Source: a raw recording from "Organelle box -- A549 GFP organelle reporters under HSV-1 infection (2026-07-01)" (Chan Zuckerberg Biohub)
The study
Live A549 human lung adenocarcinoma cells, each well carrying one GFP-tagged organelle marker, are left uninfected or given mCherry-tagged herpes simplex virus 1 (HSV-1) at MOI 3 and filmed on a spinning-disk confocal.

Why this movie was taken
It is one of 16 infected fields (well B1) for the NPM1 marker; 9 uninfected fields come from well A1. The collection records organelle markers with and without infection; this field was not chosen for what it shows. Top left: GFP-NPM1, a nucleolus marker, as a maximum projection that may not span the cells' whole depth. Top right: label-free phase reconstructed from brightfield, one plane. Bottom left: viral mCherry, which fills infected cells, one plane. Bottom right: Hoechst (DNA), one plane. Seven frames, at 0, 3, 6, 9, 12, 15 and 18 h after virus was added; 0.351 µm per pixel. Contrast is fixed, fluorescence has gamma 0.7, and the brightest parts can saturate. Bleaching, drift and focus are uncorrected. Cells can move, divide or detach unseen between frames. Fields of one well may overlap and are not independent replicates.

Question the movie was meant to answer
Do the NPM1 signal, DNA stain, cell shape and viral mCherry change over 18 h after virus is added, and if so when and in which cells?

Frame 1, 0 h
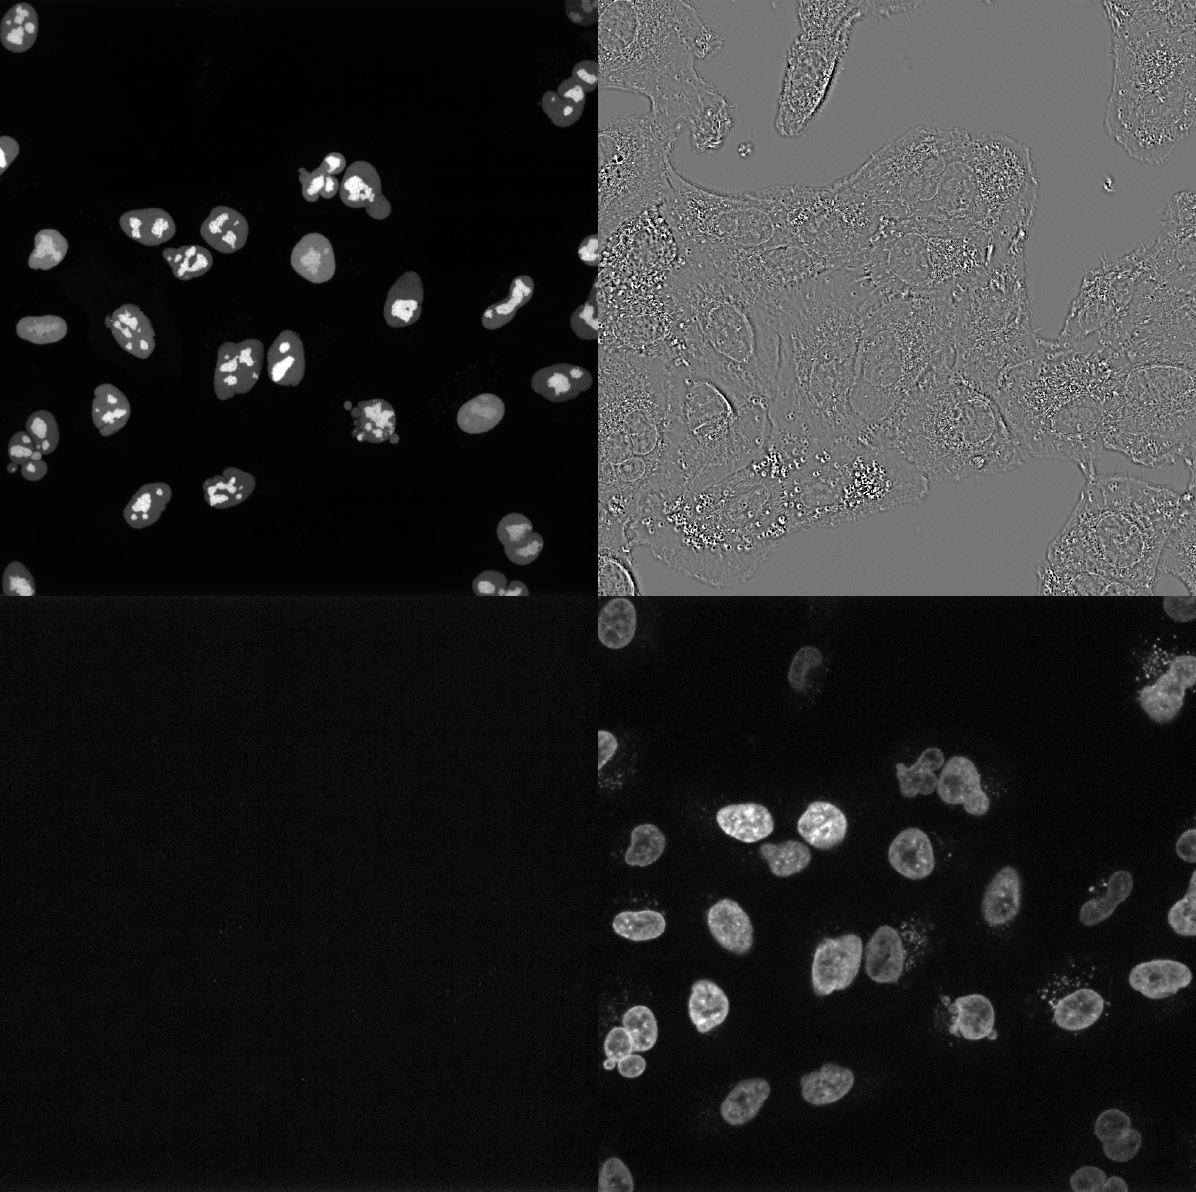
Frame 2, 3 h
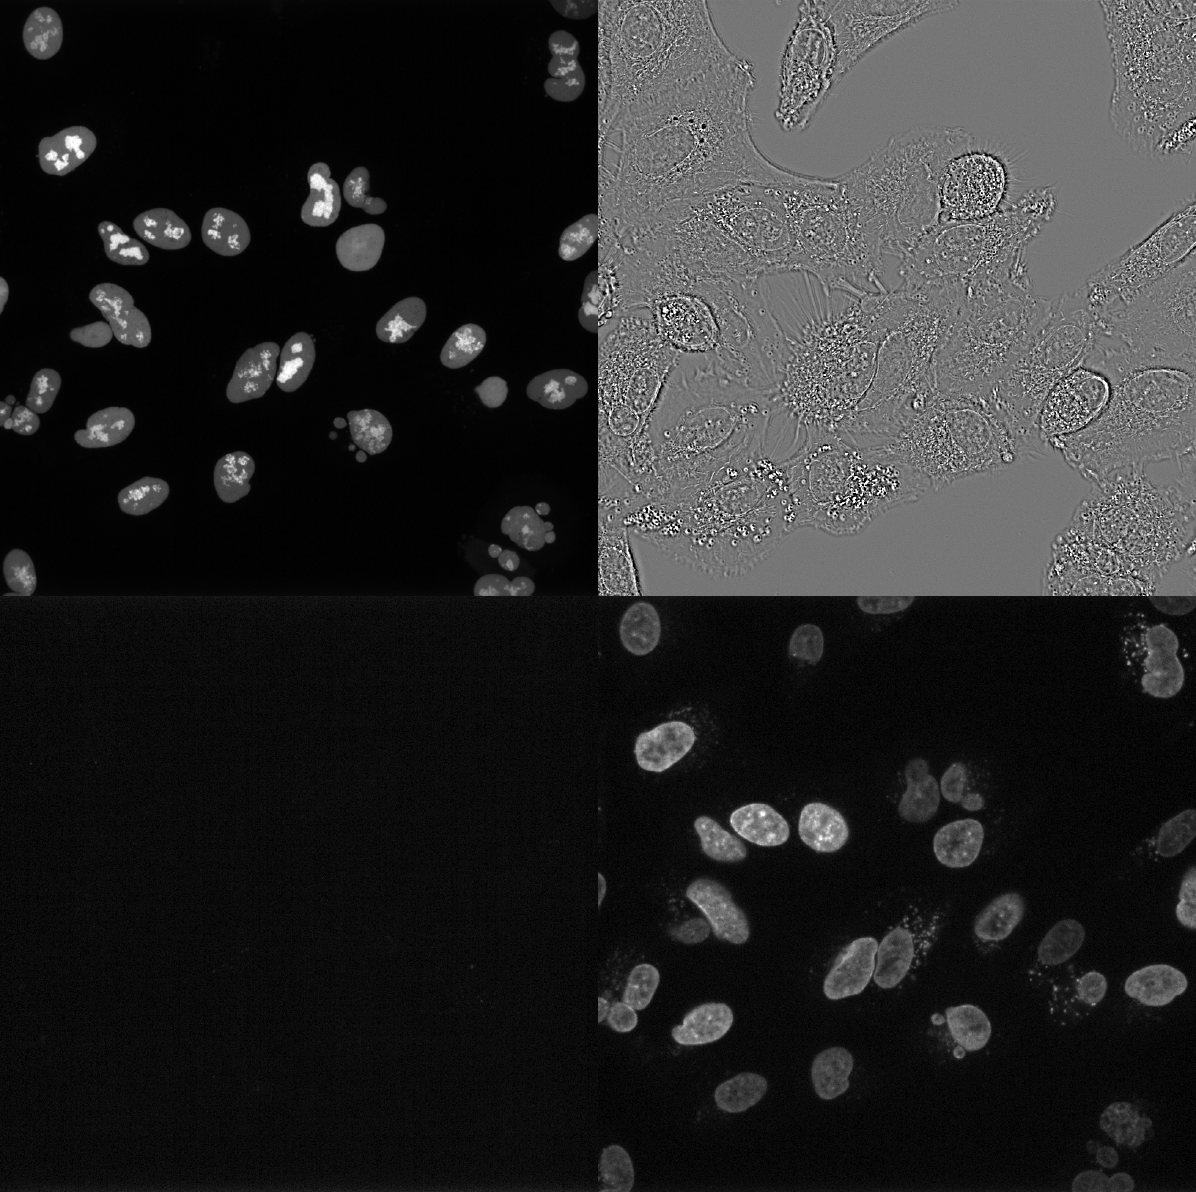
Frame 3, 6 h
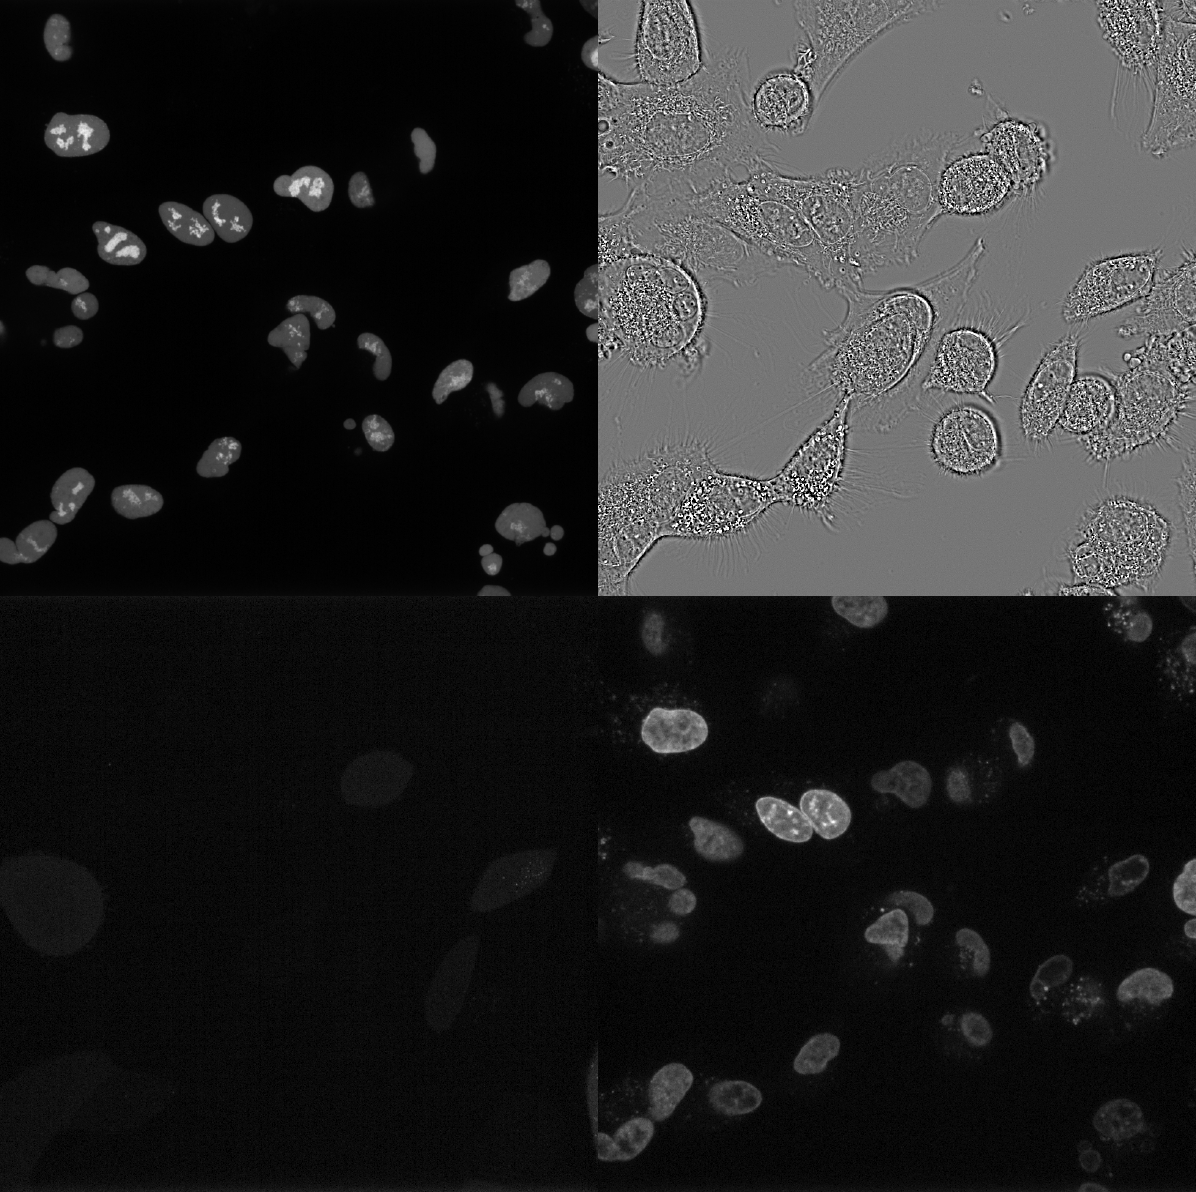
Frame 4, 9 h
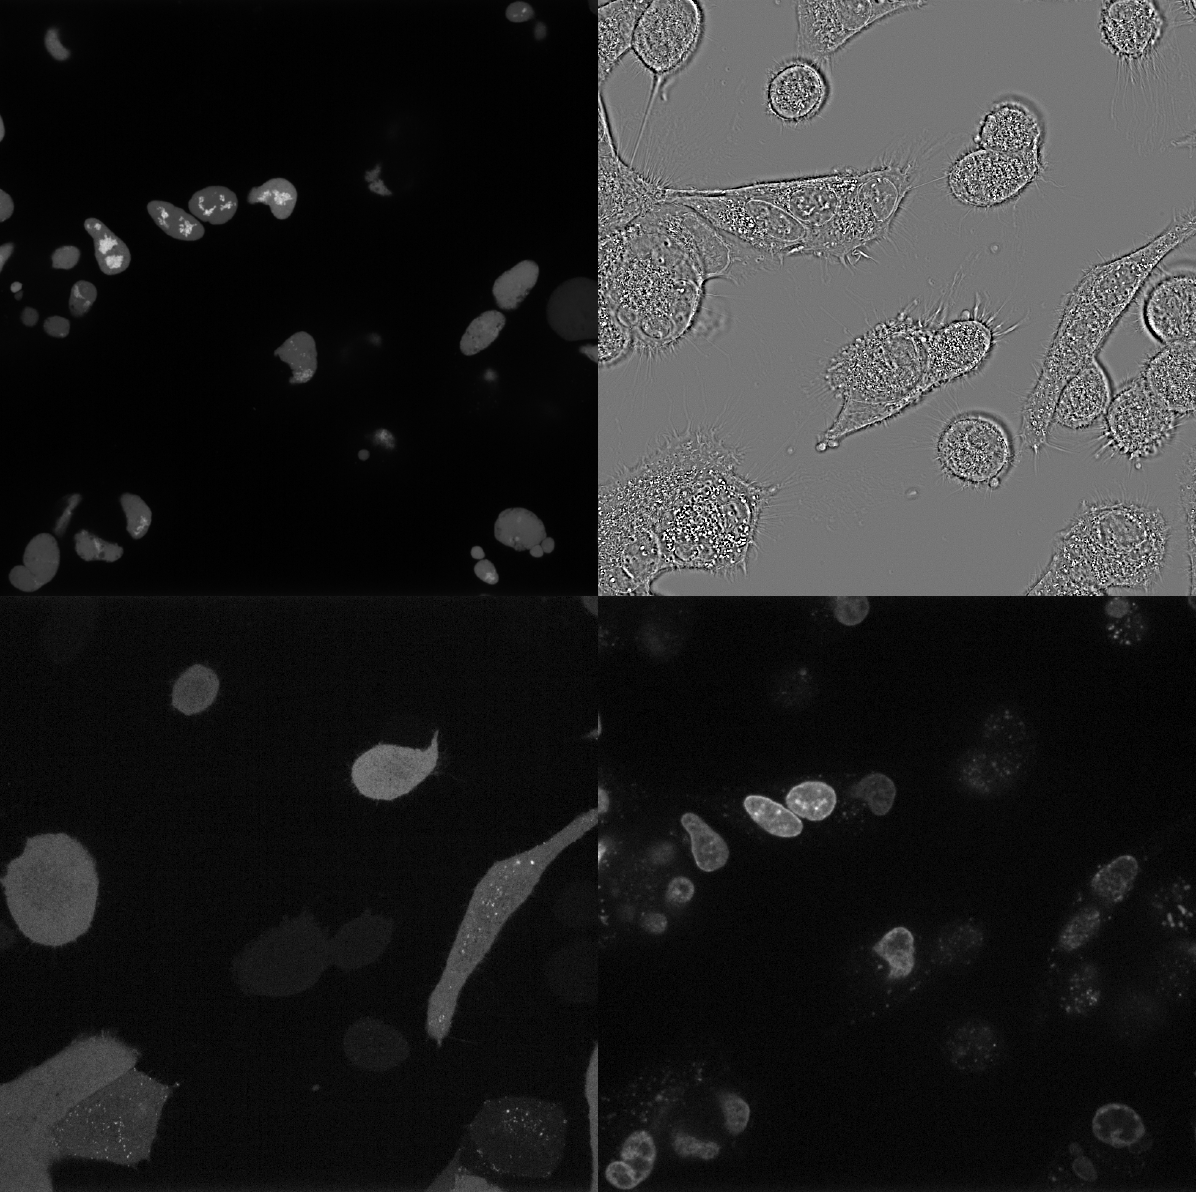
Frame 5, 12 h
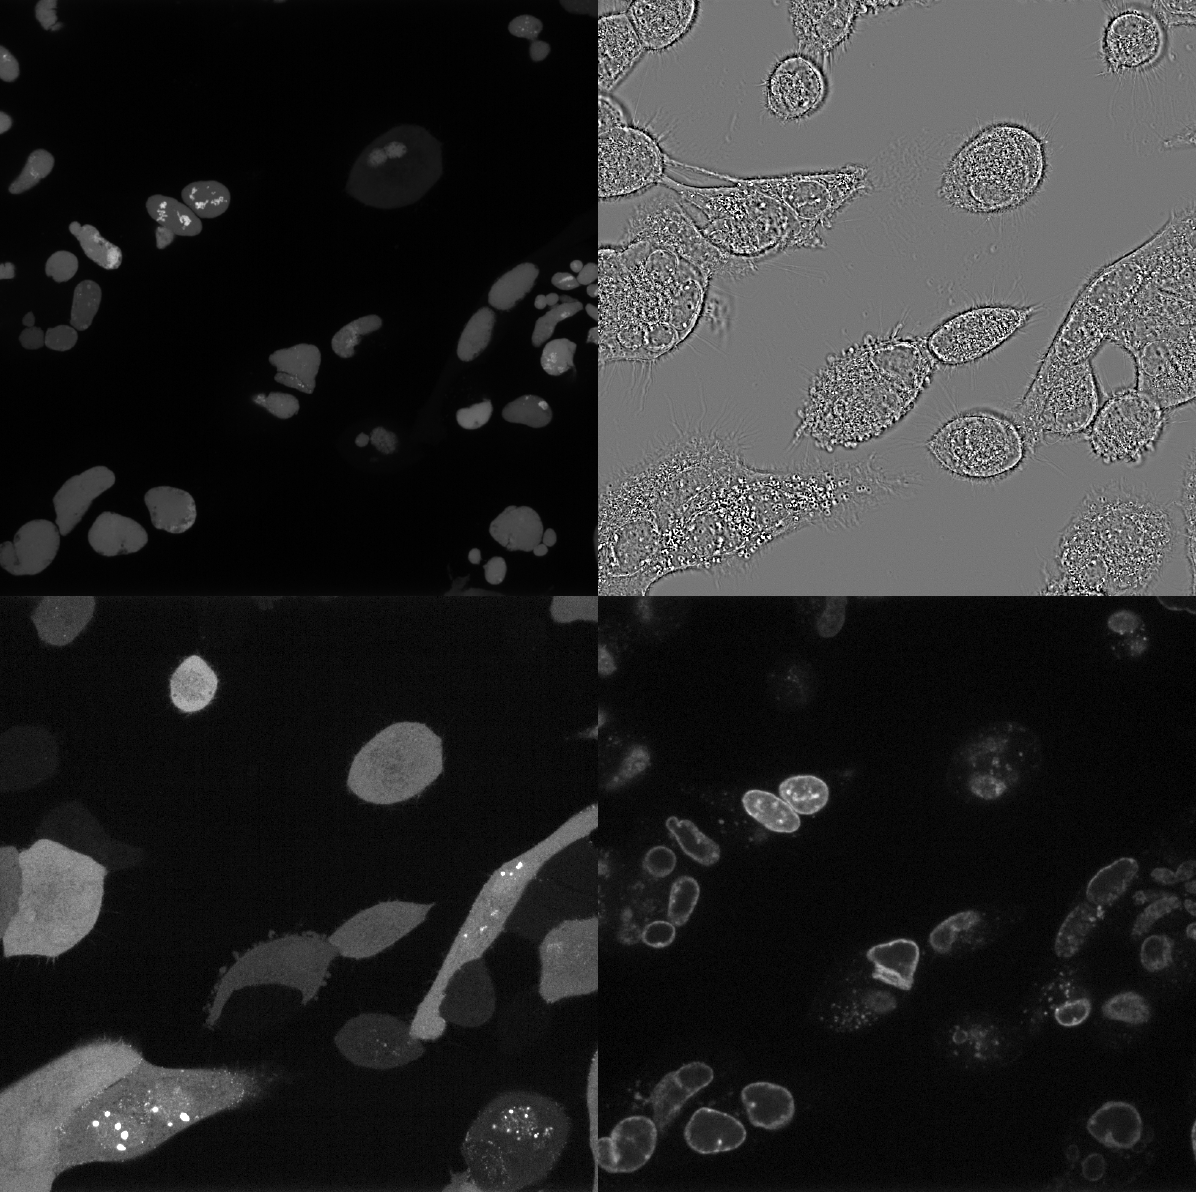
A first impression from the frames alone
Nucleoli become granular before reporter is detectable, and granulation is separable from full NPM1 dispersal. Seen: by 3 h most compact NPM1 bodies are dimmer and ragged, and the typical nucleolus-to-nucleoplasm ratio is about 3.9, down from 5.2. mCherry is undetectable and few cells have rounded. Sampled uninfected fields keep compact nucleoli. Several flat cells then hold bright but granular nucleoli to 9 h, while mCherry-positive cells have nearly uniform NPM1. Inference: there may be two steps. An early loosening of the granular component could come from incoming virion proteins, immediate-early products or a soluble factor in the inoculum, and a later loss of retention accompanies viral expression. Inhibition of host transcriptional kinases is one guess, because CDK9 inhibition disperses nucleoli in other cells. A medium or well effect is not excluded, since there is one well of each kind.

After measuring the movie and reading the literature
Herpes frays nucleoli before its reporter shows
In one infected well, 22 of 27 lung-cell nuclei scored with labels hidden had ragged, granular nucleoli three hours after herpes virus was added, when none of 104 measured nuclei showed the viral red reporter and none of 14 scored uninfected nuclei looked granular.

NPM1 marks the granular component, the outer body of the nucleolus where ribosomes are assembled. In healthy A549 cells it forms smooth, bright bodies. The first reader saw these become ragged by 3 h after HSV-1 addition, before the viral reporter appeared. That is correct, within one infected well and one control well.

The tests that would name the cause are missing: mock inoculum, inactivated virus, an immediate-early marker, replicate wells and frames before 3 h. So the change is seen; its cause is inferred.

In the main field nucleoli are compact at 0 h and mostly granular at 3 h. With labels hidden, 22 of 27 infected nuclei at 3 h were scored granular, against 0 of 14 at 0 h and 0 of 14 uninfected. NPM1 contrast fell and median texture rose in 4 of 4 infected fields by 3 h; texture rose in 0 of 2 controls. Not every measure agreed: a strict texture cut-off showed no rise in the main field, and nucleolar counts and outline were weak. No nucleus of 104 had detectable mCherry at 3 h, and 82 of 90 did at 15 h. Controls share the projection and display, and unsaturated, contrast-matched nuclei still show the effect.

Is granulation separable from dispersal? In time, in 2 of 5 hand-tracked cells. One stayed granular from 3 to 12 h and dispersed as mCherry appeared; a neighbour stayed granular to 18 h, with at most faint mCherry. Two others were compact at 3 h and merely late. Against a clean second step tied to viral expression, 15 of 104 mCherry-negative nuclei were already near uniform at 3 h. The reporter is a late read-out, and one process running at different speeds fits better than two proven steps.

An early effect of infection is the best reading. One pair of touching cells differed at 3 h, which a uniform medium effect would not predict, but that is thin. The CDK9 idea has indirect support in print: CDK inhibition scatters NPM1-GFP, and ICP22 binds CDK9. Nothing here tests it.

That HSV-1 disperses B23/NPM1 is known and involves UL24. The nearest study, in fixed HeLa cells, reports B23 not markedly affected until after 8-14 h. What remains new is an earlier change of shape in a live tagged protein; texture may simply be an earlier sign than loss of localisation. I did not find this stage in open-literature searches; key older papers were not read. The dataset has no paper.

Decisive test: replicate mock-inoculum and infected wells, imaged every few minutes from 0 to 4 h with an immediate-early marker.

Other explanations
1. Medium, inoculum or well stress without infection (about 20%): for, single wells and no mock inoculum; against, cell-to-cell differences at 3 h and later progression with mCherry.
2. On kinetics, one continuous process with cell-to-cell delay rather than two steps (about 60%): for, graded ratio fall, late cells A and D, near-uniform NPM1 before reporter in 15/104; against, plateaus in B and C.
3. On mechanism, UL24 alone causes the 3 h change (about 20%): for, UL24 redistributes B23; against, 3 h looks early for it, but UL24 was not measured.
4. On mechanism, virion proteins before viral transcription (about 15%): possible within 3 h; untestable.
5. Imaging or processing artefact (about 3%). GFP is a maximum projection, reduced in size, gamma-displayed and saturating. Controls share all of this; unsaturated and contrast-matched nuclei show the effect; edge sharpness is not reduced at 3 h. Projection and downsizing should fill or blur gaps rather than make them (inference), though a change in nuclear height or tilt was not measured. mCherry is one plane, so out-of-plane cells could be missed, most of all once rounded; 0/104 at 3 h does not mean no viral expression. Three-hour sampling could hide a fast transition.

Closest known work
Nearest: PMC2885023 (opened, passages). HSV-1 in HeLa, MOI 5, fixed; B23.1 not markedly affected until after 8-14 h p.i., citing Calle 2008. Same virus and protein; here NPM1-GFP in live A549 is visibly granular at 3 h. What is left as new is that earlier morphological stage and its timing, in one well.
PMC3019417 (opened, whole abstract-length paper): HSV-1 redistributes B23; UL24 involved and sufficient. Same outcome; no granular stage or live timing.
PMC10723795 (opened, passages): CDK inhibition disperses NPM1-GFP into small globules; drug, no virus.
PMC4169428 (opened, passages): ICP22 inhibits CDK9; no nucleolar readout in the passages read.
PMC10374626 (opened, passages): HSV-1 single-cell imaging 1.5-12 hpi in HeLa with nucleoli segmented by C23; the passages read state only that HSV-1 modifies nucleoli. Its supplementary data, not seen, may bear on this.
PMC10535440 (opened, passages): UL24 and nucleolin dispersal at 18 hpi.
PMC12548426 and PMC5165206 (not opened, search abstracts only): bunyavirus NSs proteins, RPB1 and nucleolar disorganisation.

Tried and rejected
Texture cut-off at the control 95th percentile, component counts, perimeter irregularity and within-nucleolus CV did not separate the 3 h state reliably; the claim rests on texture medians, contrast matching and masked scoring. Saturation, defocus and dimming alone were tested and do not explain it. Total NPM1-GFP per segmented nucleus falls (main 4.57e5 at 0 h to 2.0e5 at 6-9 h), but area also falls and cells round, so loss was not separated from geometry. Track G (uniform at 3 h) has uncertain identity afterwards; F was not followed; D was lost after 9 h. Per-cell prediction of reporter onset from the 3 h state was not tested. Other fields were not opened (limit of five).

